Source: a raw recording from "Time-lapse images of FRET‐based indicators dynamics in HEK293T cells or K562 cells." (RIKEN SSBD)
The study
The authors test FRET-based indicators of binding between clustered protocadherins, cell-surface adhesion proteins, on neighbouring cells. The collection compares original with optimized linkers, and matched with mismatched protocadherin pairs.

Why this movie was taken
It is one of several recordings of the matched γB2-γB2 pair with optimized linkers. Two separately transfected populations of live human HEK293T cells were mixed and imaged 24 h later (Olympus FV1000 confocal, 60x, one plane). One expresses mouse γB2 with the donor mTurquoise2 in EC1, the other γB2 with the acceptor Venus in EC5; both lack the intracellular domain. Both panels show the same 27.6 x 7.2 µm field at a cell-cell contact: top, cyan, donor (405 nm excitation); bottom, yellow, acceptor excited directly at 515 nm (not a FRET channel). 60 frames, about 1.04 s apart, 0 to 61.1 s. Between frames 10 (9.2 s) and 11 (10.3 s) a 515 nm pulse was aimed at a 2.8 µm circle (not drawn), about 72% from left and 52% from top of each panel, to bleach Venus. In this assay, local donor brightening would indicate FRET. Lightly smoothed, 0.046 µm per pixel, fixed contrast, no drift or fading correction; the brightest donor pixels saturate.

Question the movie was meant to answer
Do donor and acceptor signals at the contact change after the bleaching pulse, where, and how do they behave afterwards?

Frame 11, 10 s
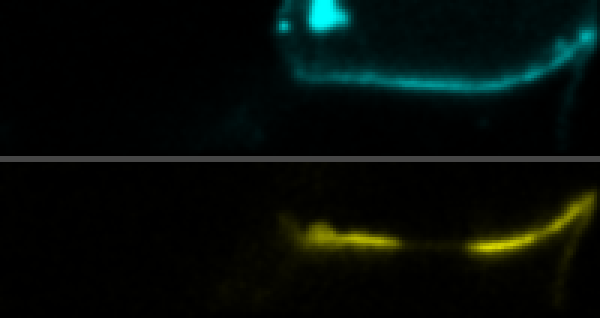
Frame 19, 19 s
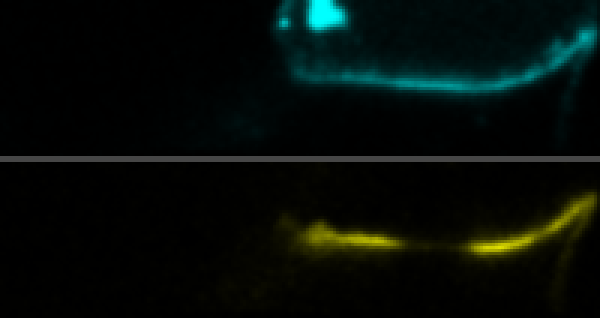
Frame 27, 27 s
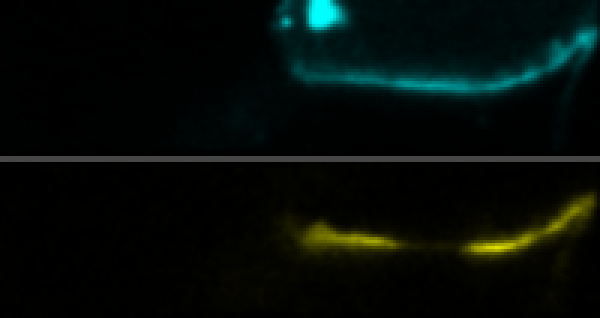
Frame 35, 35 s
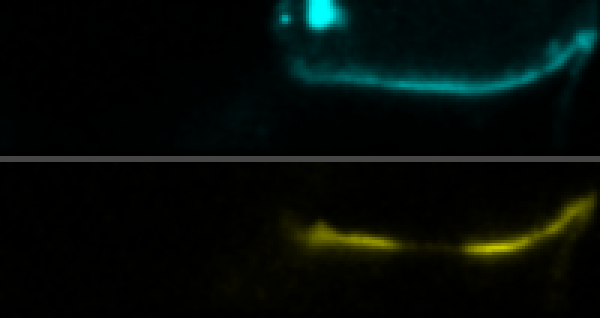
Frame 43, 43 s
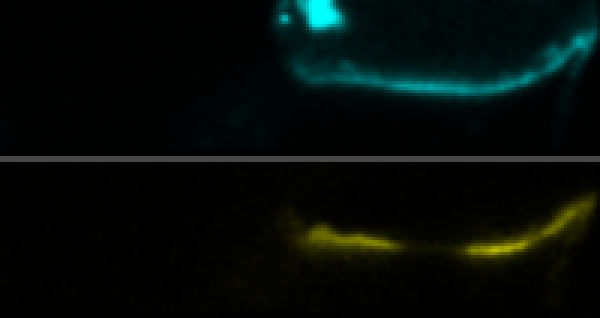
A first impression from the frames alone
Acceptor-side γB2 shows almost no exchange for about 51 s although it lacks its intracellular domain. The Venus gap appears in one frame, stays about 3.5 µm wide and nearly empty to the end, and its edges hardly soften. My notes put effective diffusion below about 0.001 µm²/s, whereas a free membrane protein (about 0.1 µm²/s) would have refilled most of it. The missing domain rules out anchoring through γB2's own tail. The extracellular region, through trans pairs linked by cis contacts, is therefore the likeliest holder (inference). Both edges hold, and neither lateral entry nor insertion from inside the cell replaces acceptors. Crowding or indirect linkage through endogenous partners remains possible.

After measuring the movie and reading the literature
Tailless protocadherin barely moves at cell contacts
When the fluorescent tags on an adhesion protein were bleached along a short stretch where two cells touch, the dark gap hardly refilled in about 50 seconds in six of six contacts, so the protein is nearly stuck in place although most of its internal tail was removed; what holds it was not tested.

The cause comes first, because it is the weak part. To show that γB2's extracellular region holds it, one must bleach contact-free membrane and trans-dead, cis-dead and full-length γB2. None of these can be opened here. What follows establishes immobility at matched γB2 contacts in HEK293T cells, and nothing wider.

Clustered protocadherins are thought to build zippers between membranes by alternating trans and cis bonds. This FRET movie doubles as a mobility test, because Venus-γB2 is bleached along a short stretch. The gap is 3.56 µm wide at first and 3.50 µm at the end. After correction for scan fading, 2.8% of the lost signal returns in about 50 s, whichever averaging width is used. Its edges broaden at rates equal to 0.0010 and 0.0003 µm²/s. Known motion injected into the same profile would have refilled 11% at 0.01 µm²/s and 75% at 0.1.

The gap persists in 6 of 6 contacts. Core refill ranges from -0.1 to 5.6%, against 11-13% injected at 0.01. The highest value comes from one original-linker contact that slides, and it could hide a mobile pool near 10%. Edge rates in ten edges scatter around zero by about 0.001, some positive and some negative beyond their fit errors. I therefore claim a limit near 0.001, not a rate.

Display processing is unlikely to create this. The 0.11 µm smoothing is well below the 0.37 µm edge width, the gap is not clipped to black, and slight clipping before the bleach affects 1.3% of contact pixels. The single plane and unknown temperature are real limits.

The donor brightens in all six gaps (1.18- to 1.60-fold), so some bleached molecules were trans-engaged. Short-tailed LI-cadherin diffuses at 0.124 µm²/s in HEK293 contacts, so trans contact alone need not freeze a protein. Tailless E-cadherin is also mobile, which cuts both ways: it makes γB2 unusual, but shows that ectodomain binding does not generally immobilise. The nearest paper, PMC11830823, finds ordered zigzag arrays of tailless γB4 at HEK293T contacts. I put such an array at about 0.55, with crowding next at 0.20. A remaining juxtamembrane piece or endogenous partners are not excluded.

The source paper's Fig. 2d caption says bleached-region Venus was plotted over time, but the text read does not discuss mobility. What is left as new is the live kinetics for γB2: a new case of an expected kind. Full-length γB2 is the sharpest next comparison, since full-length γB4 shows no regular order.

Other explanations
1. Trans dimers plus high density or jamming in the cleft, without ordered cis contacts: about 0.20. For: strong Venus enrichment at contacts. Against: LI-cadherin is mobile in HEK293 contacts, but relative density is unknown.
2. Anchoring by remaining juxtamembrane residues or endogenous full-length protocadherin partners: about 0.13. The deletion starts at residue 739, so a short stretch may remain (inference). The reader's 'rules out' is safe only for the deleted part.
3. Photodamage or crosslinking by the full-power pulse: about 0.06. Crosslinked molecules could block entry; no lower-power bleach to test it.
4. Generally slow membrane at an unknown imaging temperature: about 0.06; no contact-free bleach.
5. Recovery hidden by scan fading: rejected; flank-corrected core refill is at most 5.6% in six contacts against 11-13% injected at D = 0.01.

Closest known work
Nearest: PMC11830823 (passages opened): γB4 lacking its intracellular domain forms ordered zigzag arrays at HEK293T contacts; full-length γB4 does not. Same family, tail deletion and cell type; another isoform, static EM, and no live mobility found by word search. Left as new: the live, one-minute lack of exchange, and for γB2.
PMC8593154 (opened): same data; Venus trace plotted by caption, not discussed.
PMC8901172 (passages opened): cis/trans zipper model; no live mobility seen.
PMC3478510 (passages opened): short-tailed LI-cadherin fully recovers in HEK293 contacts, D = 0.124 µm²/s; same kind of assay, opposite outcome.
PMC4728362 (passages opened): tailless E-cadherin recovers fast, immobile fraction as in the non-functional mutant (about 31-35%); opposite outcome.
PMC3847041, PMC4660814 (searched inside): no FRAP match. PMC5106212 (searched inside): γB2 structure; no FRAP passage returned.

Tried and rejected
Against or limiting the reading:
- Refill is not zero: 5.6% (7.5% wide) in one original-linker movie, whose gap also slides along the contact (right edge 3.61 to 3.95 µm); 4.5% in one optimized movie with wide averaging. By interpolation a 5.6% refill would allow about an 11% mobile pool at D = 0.1; the other five allow about 5% or less.
- Refill values depend on the flank chosen, by 2-3 points in the original-linker movies.
- Ten edge slopes average about 0.0002 (SD about 0.001) µm²/s; five exceed zero by more than 2 fit errors (up to 0.00125) and two are clearly negative (-0.0009, -0.0018), so systematic error exceeds the fit errors. Only a limit is claimed.
- Two of twelve edges were not fitted because they lay at the end of the traced contact.
- Flanks drop about 8-13% at the pulse itself, so light reaches beyond the circle or a fast pool is lost; not resolved.
- Donor flanks drift up to 1.10 in two movies.
- Haze beside the gap rises slightly: too mixed with blur to be a mobile control.
- Scan fading of contact against donor-poor membrane as a mobility readout: overlapping, uninformative.
- Donor mobility cannot be judged, because donor brightness follows local acceptor loss.

